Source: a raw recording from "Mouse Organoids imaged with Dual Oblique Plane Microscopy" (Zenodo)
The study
The authors imaged live mouse mammary gland organoids in 3D every 11 min for 24 h by dual-view oblique plane (light-sheet) microscopy. The archive demonstrates segmentation of cells in 3D colonies.

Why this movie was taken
It is the authors' six-frame, half-resolution tutorial sample of one organoid in 3D culture, not chosen here for any event. No treatment or stimulus is recorded. Tissue, labels and interval are inferred from the paper. Magenta: cell membranes (tdTomato). Green: nuclei (SiR-DNA dye). Top left, top right and bottom left: x-y sections at -5.9, 0 and +5.9 µm from the organoid's middle, each the mean of 3 planes (about 1 µm); which side faces the coverslip is unknown. Bottom right, grey: maximum projection of DNA through the 56 µm stack, where nuclei at different depths overlap. Each panel is 47 x 49 µm, 0.116 µm per pixel, enlarged from 0.348 µm voxels. No clock; about 55 min in all if frames are consecutive. Place within the 24 h is unknown. Cells can enter or leave a section by moving in depth. Display contrast is fixed, but earlier re-centring or brightness rescaling between frames cannot be excluded.

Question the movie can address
What, if anything, changes in the organoid's shape and in its cells' and nuclei's positions, shapes and number across the six frames?

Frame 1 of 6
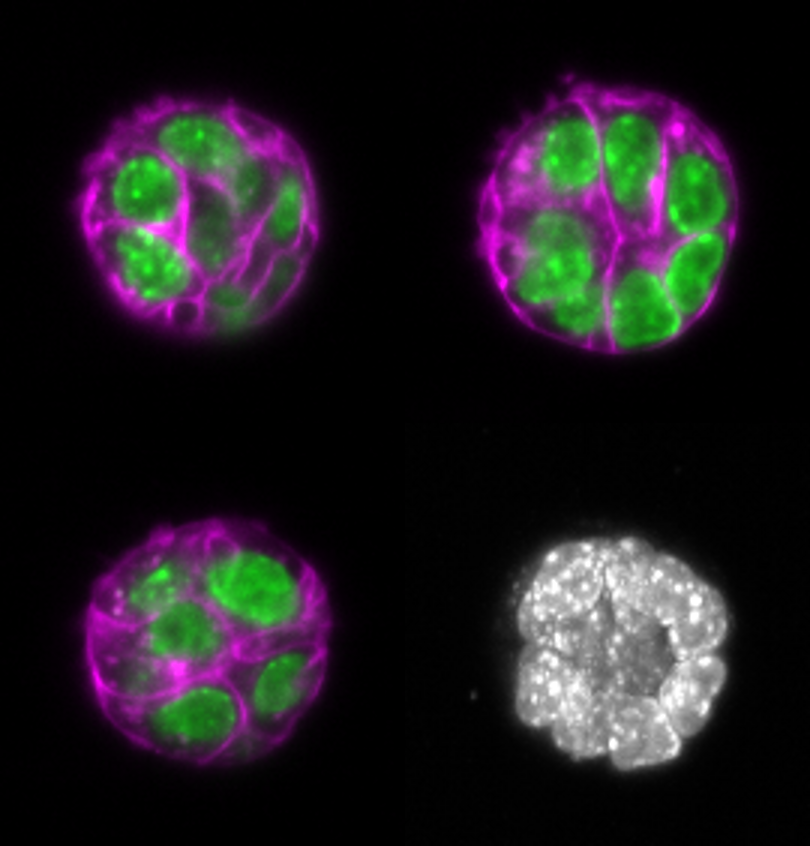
This mouse mammary organoid is a compact ball of epithelial cells about 34 µm across. The tdTomato membrane marker outlines each cell, and SiR-DNA shows its chromatin. In other work, mammary epithelial cells in 3D matrix adhere through cadherin junctions, anchor to the matrix through integrins, and can rearrange, divide, polarise and hollow out a lumen. Some such colonies also rotate as a unit. With no treatment recorded, the series probes baseline behaviour over roughly an hour: whether cells move, deform or divide.

The cells are now closely packed, with no clear open lumen. In the middle section, about eight nuclei lie toward the periphery, while cell borders converge near the centre, so the cells are probably wedge-shaped, with their narrow ends inward. This could precede apical-basal polarity, but no polarity or lineage marker can confirm it or separate luminal from myoepithelial cells. The shared outer surface is smooth and rounded, consistent with cortical tension and cohesion, except on the upper-left flank, where small membrane projections suggest blebs or protrusions.

The nuclei are smooth ovals speckled with chromocentres, the clustered pericentromeric heterochromatin typical of mouse interphase cells. No condensed mitotic plate or separating chromosome pair is evident, although overlap in the projection could hide one.

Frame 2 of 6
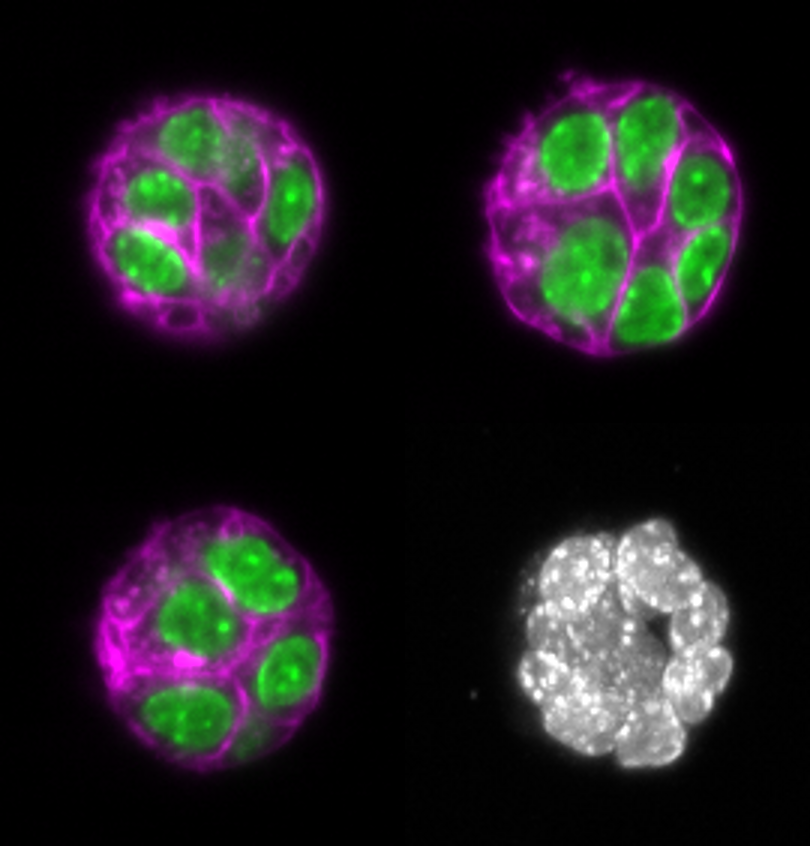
The cells are shifting inside the ball while its overall size and rounded outline hold, so the tissue stays cohesive but is not static. In the middle section, about six nuclei replace the earlier eight. The overlapping group on the left gives way to one large oval, most simply because nuclei moved in depth, not because they fused or were lost. In the sections on either side of the middle, some nuclei broaden while others fade. A uniform depth offset fits this poorly; tilting or rotation of the colony, or separate nuclear movements driven by the cytoskeleton, are possible.

One upper cell now visibly tapers from the periphery to the central meeting point, strengthening the wedge-shape reading. The tdTomato-rich flank remains ruffled, suggesting continued membrane activity, with no clear lumen.

Chromocentres look sharper, mainly at +5.9 µm, perhaps from better focus, and the chromatin remains interphase-like. One notched nucleus may be indented or two overlapping nuclei; it is not evidence of division.

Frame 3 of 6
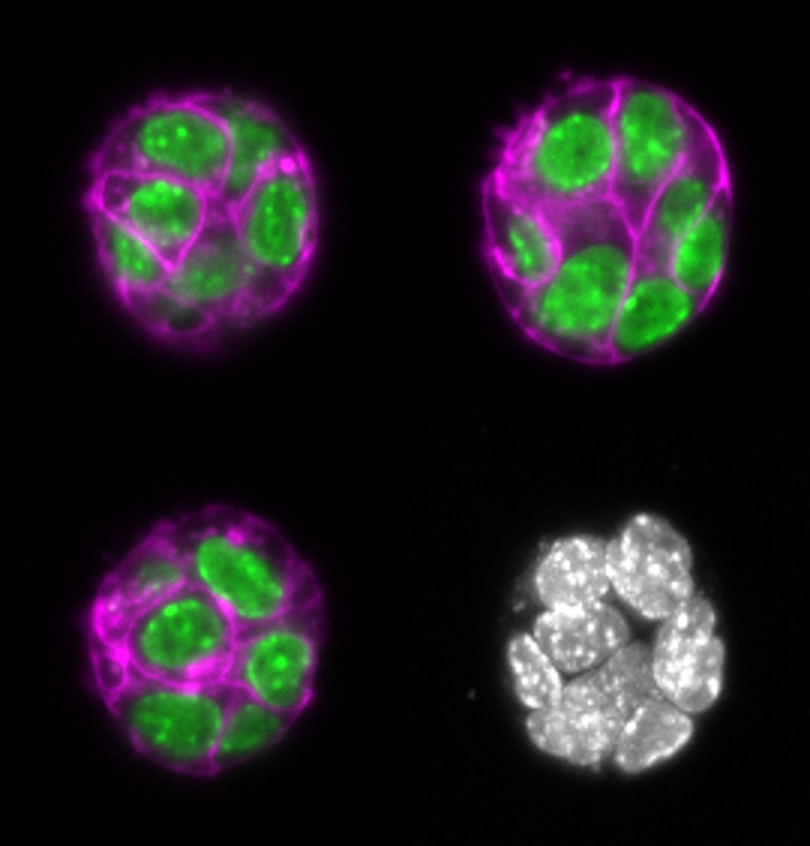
The organoid's cells keep shifting past one another within a cohesive ball. In the middle section a small, membrane-wrapped nucleus now sits on the left flank, making about seven. It lies directly over a nucleus that has shrunk in the -5.9 µm section, and the DNA projection already held a nucleus there, so it most likely moved in depth rather than arising by division. In-plane, the nuclei at -5.9 µm swing roughly 8° clockwise about the section's centre, while those at +5.9 µm swing about 5° the other way. A rigid ball cannot do both, so cells probably slide past one another, even if tilting adds to it.

At +5.9 µm the right nucleus also turns about 25° anticlockwise, judged by its chromocentre pattern, far more than its section as a whole. The nucleus may be spinning inside its cell or turning with it.

In the lower-left cell, the nucleus lies closer to the outer surface, leaving cytoplasm toward the centre; this could be nuclear repositioning or a different cut through a tilted cell. The ball also becomes slightly longer than wide in the middle section, with an axis ratio near 1.12. The projection's wider DNA-free gaps are not a lumen, since cells still fill the centre. Chromatin remains interphase-like, with no sign of mitosis.

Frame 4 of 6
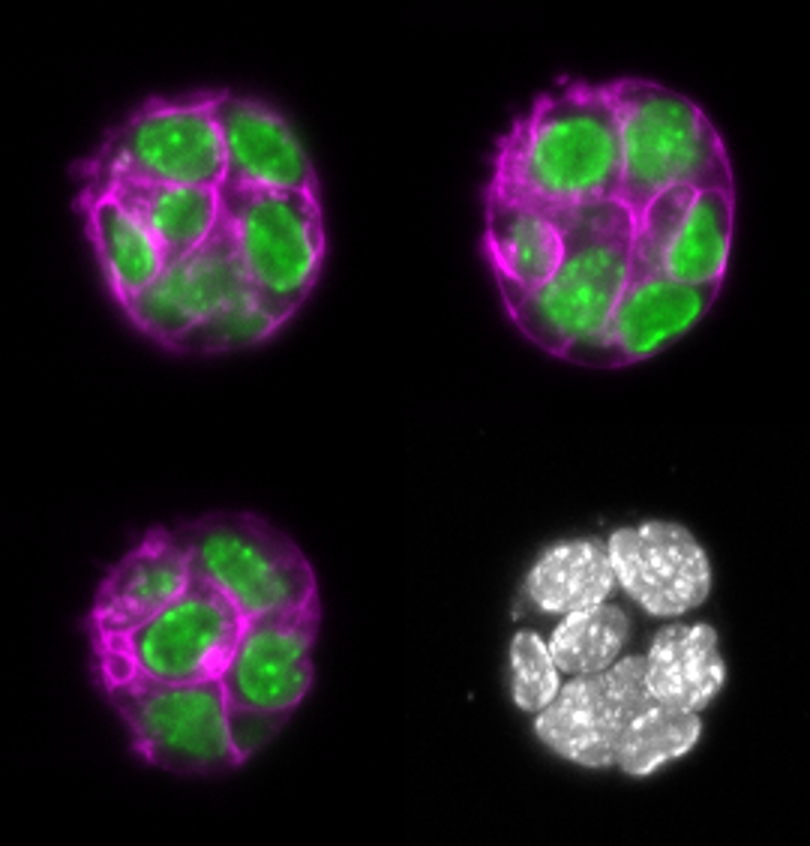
The cells keep repositioning within a cohesive ball, most visibly on the right flank. In the middle section the small upper nucleus of that pair is gone, but its membrane-outlined cell remains. The projected nuclei there now overlap in a more compact group, so the nucleus more likely left the section than was lost.

The upper-right nucleus fades at +5.9 µm, dims but broadens at the middle, and strengthens at -5.9 µm. The left and lower-right nuclei also shift toward that side. For the left nucleus this reverses the earlier trend, and the two outer sections again swing in opposite directions in-plane, so neither steady rotation of a rigid ball nor a uniform depth offset is enough. Local sliding of cells is probably involved.

At +5.9 µm, the right nucleus now carries a notch about 1.2–1.4 µm deep on its outer side, beside a dent in the cell surface. Its chromocentre pattern has turned another 20–25° anticlockwise, so the nucleus deforms as it turns; overlap could still exaggerate the notch. A tdTomato-rich patch has slid about 2.5 µm along the inner cell's border. The DNA-free core in projection roughly doubles in area, but cells still occupy it, without a visible lumen. Chromatin still looks interphase-like.

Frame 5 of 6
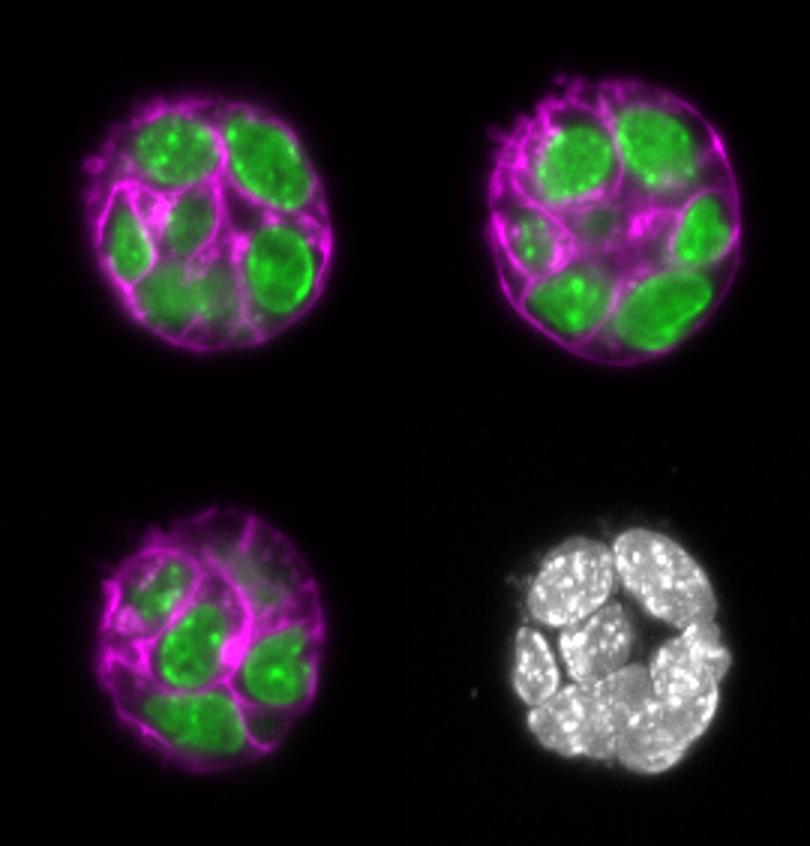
The colony keeps rearranging as a cohesive ball, with the upper-right flank continuing toward the -5.9 µm side. Its nucleus fades almost completely at +5.9 µm, while the nuclei at the middle and at -5.9 µm strengthen. The formerly staggered nuclei now project as one smooth oval, most simply through better alignment in depth, not fusion or loss. The upper-left nucleus instead gains area at +5.9 µm. Opposite movements on neighbouring flanks fit tilting better than a depth offset, although they also fit cells sliding separately, which the opposed swings of the outer sections already favoured.

The DNA-free core in projection keeps about the same area, and membrane and cytoplasm still occupy it, so no lumen is established. The inner tdTomato-rich patch enlarges at +5.9 µm and slides on by about 2.4 µm, with similar signal now near the centre of the middle section. It could be an early apical site or just folded or obliquely cut membranes; its brightest part is saturated, so only its spread can be compared.

The right nucleus keeps its notch, which moves about 20° anticlockwise along the nuclear edge together with the chromocentres. It therefore belongs to the nucleus, or travels with its turning, and is unlikely to be a neighbour passing across. A lobe also protrudes in projection. Chromocentres remain interphase-like, without visible division.

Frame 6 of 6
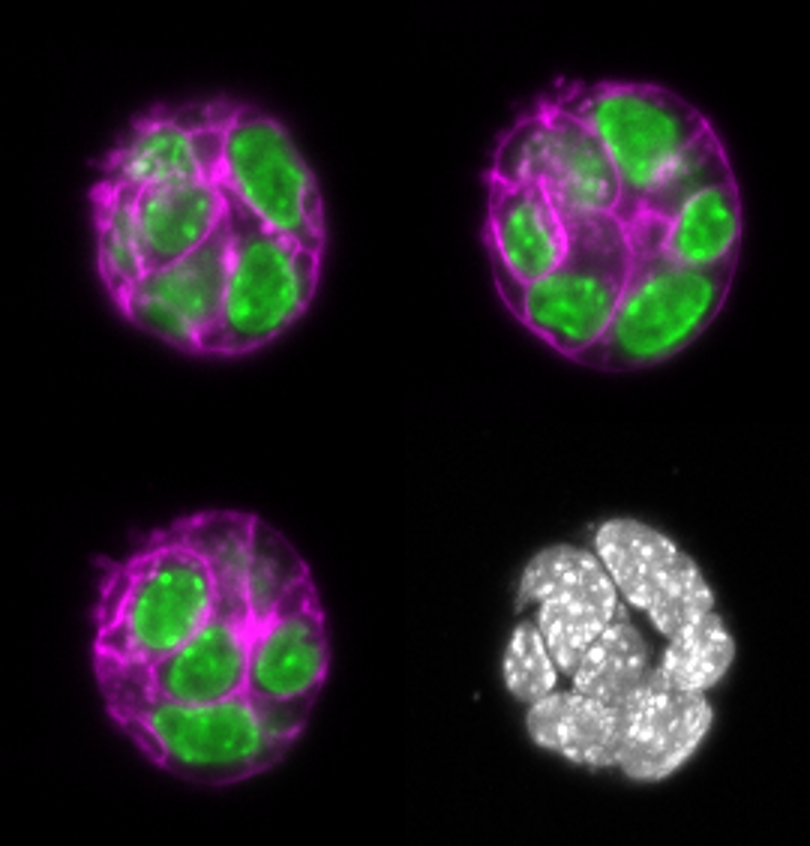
The organoid's upper-left flank rearranges most in this interval, while the ball stays cohesive. The left nucleus fades at -5.9 µm and strengthens at the middle, and the upper-left nucleus largely leaves both of those sections as a full oval appears at +5.9 µm. This shared shift could reflect tilting. However, in-plane the nuclei at -5.9 µm swing about 9° clockwise while those at +5.9 µm swing 5–7° anticlockwise, and the upper-right nuclei spread apart again in projection, so cells are also sliding past one another.

The upper-left group now projects as overlapping nuclei, or one strongly bent nucleus, with patchy DNA left at -5.9 µm and the middle. Division is unlikely, because chromocentres stay interphase-like and roughly 11 min is very short for a whole mitosis; the mixed DNA and membrane signal suggests an oblique cut through the cell's granular, tdTomato-rich cytoplasm.

The right nucleus loses its projected lobe but keeps a sharp notch, about 1 µm deep, which has moved about 30° further along its edge as the chromocentres turn 20–25°. This is persistent deformation of a turning nucleus, not a passing dent. The tdTomato-rich patch at +5.9 µm slides another 3 µm to a point where several cells meet. A fixed early apical site is not shown there, and at the middle the signal resolves into cell borders. The DNA-free core narrows, without demonstrable division, loss or lumen opening.

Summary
This mammary organoid is a compact ball of wedge-like epithelial cells, with most middle-section nuclei near the periphery. In human mammary organoids, blocking E-cadherin slows cells and stops collective migration [PMC10903482]; adhesion and forces were not measured here. Times assume consecutive frames.

From 0 to 11 min, middle-section nuclei fall from about eight to six as nuclei apparently shift in depth. By 22 min a small left nucleus appears there; at 33 min it has shifted partly back toward -5.9 µm while the right flank rearranges. At 44 min the upper-right nucleus has almost left +5.9 µm, while upper-left DNA gains area there. By 55 min a full upper-left nucleus occupies +5.9 µm. From 11 min on, nuclei at -5.9 µm swing clockwise in-plane while those at +5.9 µm swing anticlockwise, so the colony does not turn as one rigid body; cells probably slide past one another, with tilting possibly added. At +5.9 µm the right nucleus turns about 95° over the same 44 min, roughly 2° per minute.

Chromatin stays interphase-like throughout, and no lumen becomes demonstrable.

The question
The movie answers this partly. Positions clearly change: middle-section nuclei regroup between frames 1 and 2, and the upper flanks shift oppositely in depth in frames 4–6. Nuclear shape changes too: the right nucleus acquires a clear notch by frame 4 and still carries it in frame 6, moved along its edge as the nucleus turns. The colony stays cohesive but its long axis is about 7% greater in frame 6 than in frame 1 in all three sections. In the middle section most of this is reached by frame 3, taking the axis ratio from about 1.02 to 1.1; turning of an uneven ball could explain it. I see no convincing division or death, but section counts and overlapping projections cannot establish total cell number. Tracking in the full stack is needed to separate rotation, local movement and re-centring. In spheroids of human mammary cells, global rotation comes with one side moving faster than the other [PMC10039078], so non-rigid motion need not exclude collective rotation.

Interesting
1. The right nucleus at +5.9 µm turns 20–30° anticlockwise in every interval from frame 2, carrying its chromocentres and, from frame 4, its notch, while its section swings by only a few degrees. I am fairly confident of the turning, less so whether the nucleus spins in its cell or the whole cell rolls. The notch, about 1 µm deep at the end, could be squeezing by neighbours or a stable fold. Faster 3D imaging with a lamin reporter, plus dynein or myosin inhibition, would test this.

2. A tdTomato-rich patch at +5.9 µm slides around the inner cell from one side to a multicellular meeting point, about 9.5 µm net in 55 min, in steps of 1–3 µm. Its bright area roughly triples across the series. The steps favour one continuous patch, but its nature is open: an early apical site, membrane trafficking or folded membrane. ZO-1, Par3 or podocalyxin imaging, followed over hours, could distinguish them.

3. The upper-left flank stays ruffled in every frame while nuclei beneath it move. It may be a locally protrusive or blebbing surface, perhaps matrix-linked. Its persistence is clear; its cause is uncertain. Faster imaging with F-actin and laminin labels, plus Arp2/3 or myosin inhibition, could test this.

